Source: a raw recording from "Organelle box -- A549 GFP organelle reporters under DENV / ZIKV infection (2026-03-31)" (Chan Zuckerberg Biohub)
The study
Live human lung adenocarcinoma cells (A549), each well carrying one GFP-tagged organelle marker, were imaged in 3D every 6 h on a spinning-disk confocal, in two uninfected replicate wells, one with dengue virus and one with Zika virus.

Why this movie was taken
It is one field of many in a systematic collection of organelle markers under infection, not chosen for what it shows. This field is from dengue well C4 (9 fields with this marker; 17 uninfected fields in wells A4 and B4). Left, grey: GFP-tagged PEX3, a peroxisome marker, as a maximum projection that may not span the whole cell depth, reduced in size, gamma 0.7, brightest parts may saturate. Right, grey: label-free phase reconstructed from brightfield, one plane. Scale 0.352 µm per pixel. Only 4 frames, at 0, 6, 12 and 18 h after the first; filming began a few hours after virus was added, dose not given. No channel shows which cells are infected. Contrast is fixed; bleaching, drift and focus are uncorrected. Cells may move, divide or detach unseen between frames. Fields of one well may overlap and are not independent replicates.

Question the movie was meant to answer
Do the amount, brightness or distribution of the peroxisome signal, or the number and shape of the cells, change over 18 h in a dengue-exposed well, and would uninfected fields look any different?

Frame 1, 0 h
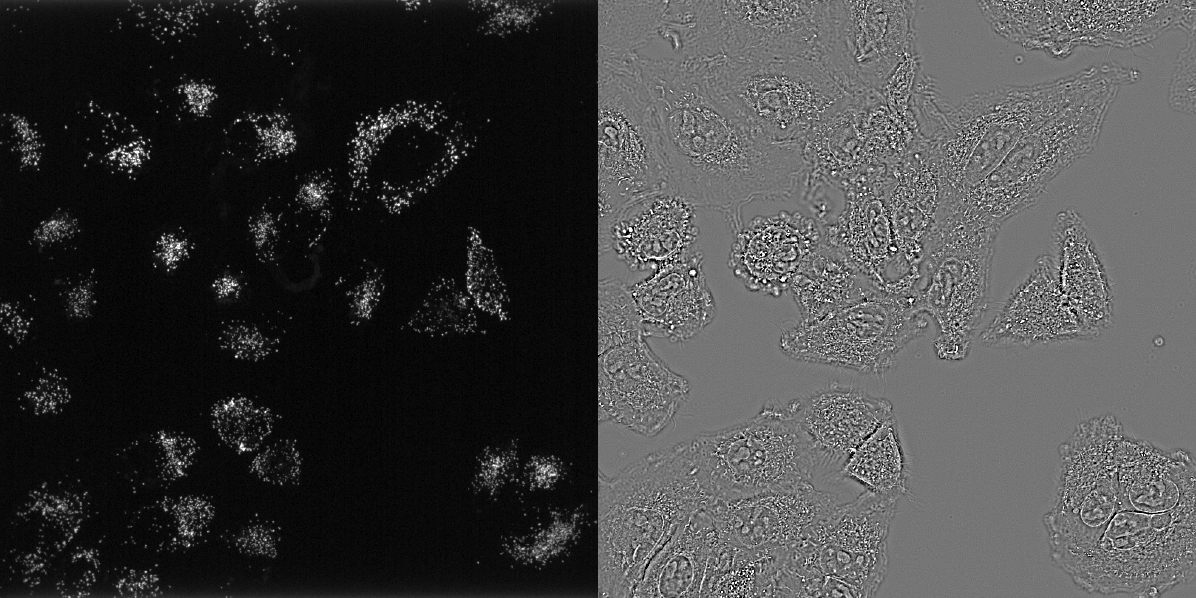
These human lung epithelial cells carry GFP on PEX3, the peroxisomal membrane protein that docks PEX19 as it delivers newly made membrane proteins. Each bright punctum is therefore probably one peroxisome or a few unresolved ones. Peroxisomes shorten very-long-chain fatty acids, help build ether lipids and break down hydrogen peroxide. They also carry some of the antiviral adaptor MAVS. In other work, dengue infection led to loss of PEX19, fewer peroxisomes and less type III interferon (reviewed in PMC6678468), so fewer puncta would be one plausible consequence here. The route is disputed: Zika capsid cut peroxisome numbers in A549 cells even when it could not bind PEX19, and dengue itself grew worse in cells without peroxisomes (PMC8874546).

At this first time point, already hours after virus was added, nearly every cell still holds many separate puncta with little diffuse GFP, so PEX3 is largely on organelles. In many cells they crowd to one side of the nucleus, probably held near the microtubule-organizing centre by dynein; in the large spread cell they surround a wide signal-free area where phase shows what look like two nuclei. Two pairs of adjoining compact cells instead have peroxisomes spread through the whole cell body, with no nucleus visible in the phase plane; they may be thick daughter cells not yet flattened after division.

Most cells are flat, in islands with free space between them. A few on the left are rounded and coarsely granular with beaded margins, perhaps stressed, detaching or not yet spread, yet they keep compact peroxisome clusters. Nothing shows which cells are infected, so this is a starting state, not an uninfected baseline.

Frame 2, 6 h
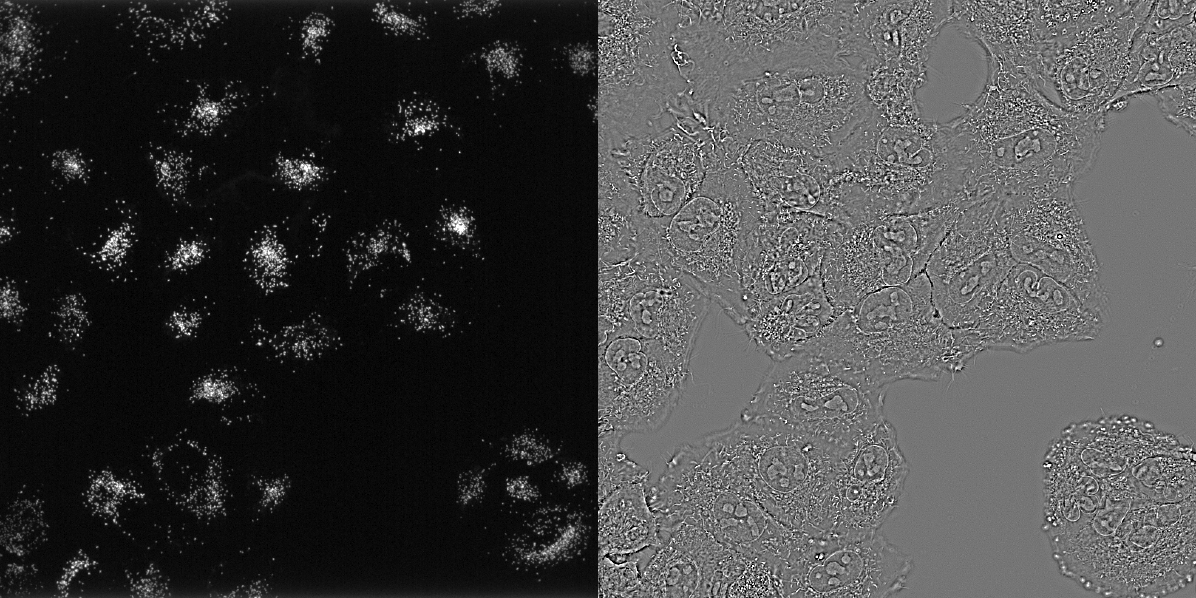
The cells have moved together into a more continuous sheet over these 6 h, covering about 76% of the field instead of 68%, while their peroxisomes persist. Islands have joined and the outlying pair is no longer separate, probably through crawling, spreading and junction formation. The rounded, granular cells are gone too. They may have flattened, but they could also have detached unseen.

PEX3 still marks abundant separate puncta in nearly all cells, with no dimming or diffuse GFP and about the same number of puncta per cell area, so there is no sign of broad peroxisome loss. Many cells hold a dense cluster beside the nucleus with a few scattered outliers. The broad ring in the large cell is no longer seen there, but a cell in the lower sheet now has its peroxisomes arranged around its nucleus. Half of all puncta still lie within about 6 µm of the nearest cluster's centre, as before, so peroxisomes are not gathering inward as a population; layouts probably vary with cell shape and microtubule organization. Individual cells cannot be followed securely.

The isolated colony has a rounder, beaded margin and more distinct peroxisome clusters. Phase shows about five or six nuclei or nuclear lobes groups where three or four were visible, so division is likelier than rearrangement alone. Uninfected fields also close up and keep their puncta over the same interval, so none of this is specific to dengue.

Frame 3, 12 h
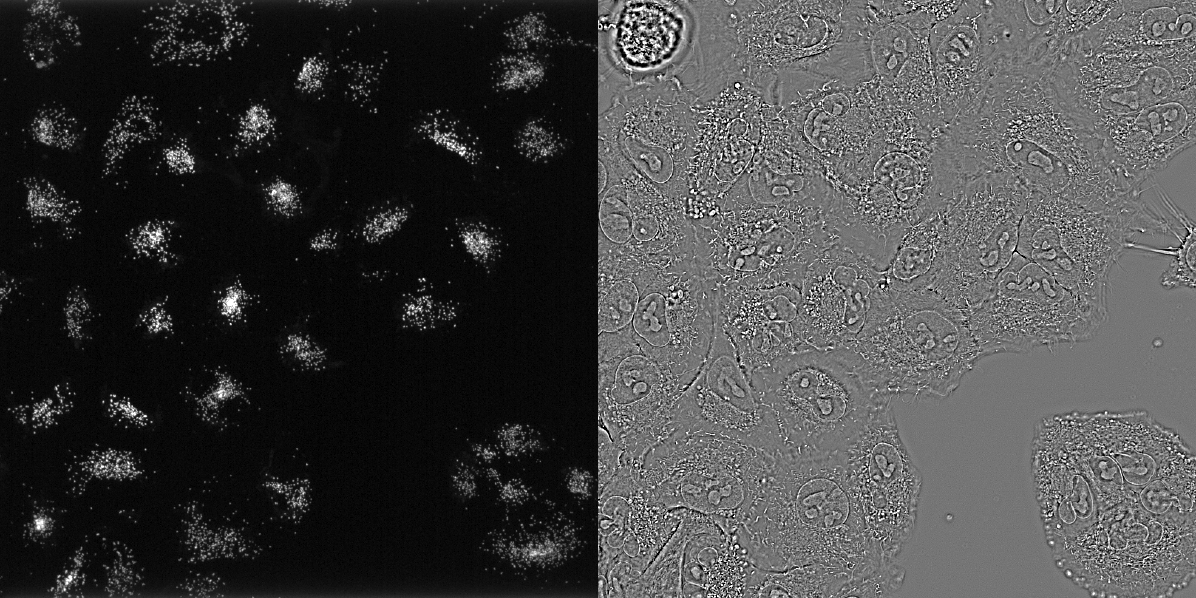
The epithelial sheet keeps closing: over these 6 h cells have filled the oval opening at its top and the notch along its lower left side, probably by crawling and spreading, perhaps with some division, and cells now cover about 85% of the field. There are roughly as many peroxisome clusters as before, perhaps slightly more, so the cell population has not collapsed.

PEX3 remains on dense, separate puncta without an obvious diffuse pool, so widespread peroxisome loss is still not evident. Most cells keep a cluster beside the nucleus, but a few have looser arcs or broad fields of peroxisomes, as at 6 h. One flat cell near the top has unusually few puncta, well below its neighbours, which could reflect low PEX3-GFP expression as much as peroxisome loss.

One cell at the upper left has rounded up. Its peroxisomes lie mostly around its periphery, with a dimmer centre about 8–10 µm inside. That would fit mitosis, with the spindle and chromosomes keeping organelles out of the middle, but without visible chromosomes early death is also possible. At the right edge, another cell has thin spikes that run straight to the edge of the sheet, either exploratory filopodia or retraction fibres.

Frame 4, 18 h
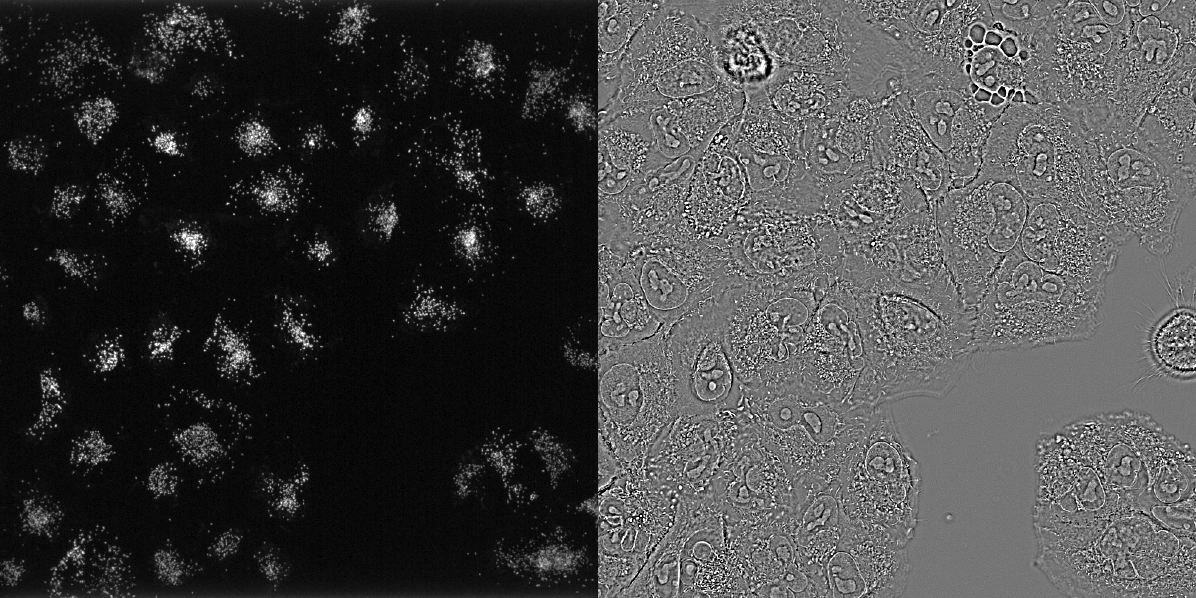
The cell population is still growing 18 h into filming: more separate peroxisome clusters fill the sheet than at 12 h (about 60 against 51), including small neighbouring ones, probably through division plus some cells moving in. The sheet's free edge has barely advanced.

PEX3 stays on dense puncta in almost every cell, and puncta per cluster are unchanged, so capsid-driven peroxisome loss is not evident. Clusters range from tight to loose, as before, with no shared shift. One small rounded, wrinkled cell near the top shows a hazier signal, which could be PEX3 leaving peroxisomes or just out-of-focus organelles in a taller cell; it may be dying.

The round cell from 12 h is no longer at its earlier site, so its fate is unknown. A cell at the right edge is now round, with short fibres radiating from it; if it is the earlier spiky cell, retraction fibres now seem likelier than filopodia, through mitosis or detachment. Very similar round cells with radiating fibres occur in an uninfected well, so this needs no virus.

Another cell has clear bubbles up to about 6 µm wide packed around its nucleus. The nucleus keeps its outline and nucleoli, so vacuoles are likelier than death blebs. It has few peroxisomes, but the sparse cell seen nearby at 12 h had a similarly low signal and no bubbles; if they are the same cell, the low signal came first.

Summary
These lung epithelial cells keep their peroxisomes while they spread, join and probably divide. PEX3 sits in the peroxisomal membrane and helps bring in other membrane proteins, so its puncta report where peroxisomes are, not whether their enzymes or antiviral signalling work.

At 0 h the cells form separate islands, and some are rounded and granular. By 6 h the islands have joined, and by 12 h a large opening in the sheet has closed, probably by crawling and spreading. By 18 h more peroxisome clusters fill the sheet, which fits division plus cells moving in, while its free edge has almost stopped advancing. Cells cover about 68, 76, 85 and 86% of the field in turn.

Most cells hold peroxisomes beside the nucleus throughout, probably by microtubule transport. Looser fields and rings come and go, and the overall spread of puncta around their clusters stays near 6 µm. A rounded cell at 12 h, and two rounded cells and one bubble-filled cell at 18 h, are exceptions within a largely intact population.

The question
Largely answered for gross effects. All four frames show abundant PEX3 puncta in nearly every cell, with no broad dimming, loss or lasting redistribution. Detected puncta rise from about 2,250 to 3,080 and clusters from about 43 to 60, while puncta per cluster (about 51) hardly change: there are more cells, not fuller ones. Cells change from loose islands (0 h) to a packed sheet.

Three uninfected fields (wells A4 and B4) look much the same: they also close up, gain clusters and keep bright perinuclear puncta, with occasional rings and round cells. Two other dengue fields agree. One small difference deserves a proper test: punctate signal per cluster fell about 7–8% from 0 to 18 h in all three dengue fields and rose about 8–12% in the three uninfected ones. Clusters only approximate cells, the uninfected fields mostly started sparser, and there is one dengue well, so this is a hint, not a virus effect.

Modest loss, or loss in a few infected cells, could be missed. Timing may also matter: Zika-infected astrocytes had lost 60–70% of peroxisomes by 48 h (PMC6678468), later than this movie probably reaches. Staining for viral antigen and counting puncta per segmented cell across all fields, averaged by well, would test this.

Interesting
1. At 18 h one cell has large bubbles around an intact nucleus and only sparse, dim puncta, with less than half the typical PEX3 signal. It could be swelling its ER or endosomes; in other work Zika-infected cells formed ER-derived vacuoles before a paraptosis-like death (described in PMC9555206). A cell with equally little signal but no bubbles lay about 16 µm away at 12 h; if it is the same cell, low PEX3-GFP preceded the vacuoles and they did not cause it. The bubbles and low signal are clear; the cell's identity and any viral cause are not. I saw no matching cell in the three uninfected fields. ER and endosome markers with dengue NS3 staining, in infected and uninfected wells, would test this.

2. The rounded cell at 12 h has peroxisomes mainly around its periphery with a dimmer centre. Mitosis could do this, as chromosomes and spindle fill the middle, or it could accompany death. Round cells in an uninfected well have the same hollow pattern, so dengue is not required. I am fairly sure of the pattern, not of the cause. A DNA dye, a caspase reporter and imaging every few minutes would separate these.

3. The isolated colony goes from about three peroxisome clusters at 0 h to five or more later, while the visible part of its area grows only about a fifth. Phase shows more nuclei too, some lobed or with small companions, so its cells probably divided while held together by strong junctions; cells entering from beyond the field edge remain possible. I am moderately sure of the change. Nuclear and membrane labels with frequent imaging would decide, and E-cadherin blocking would test the role of junctions.

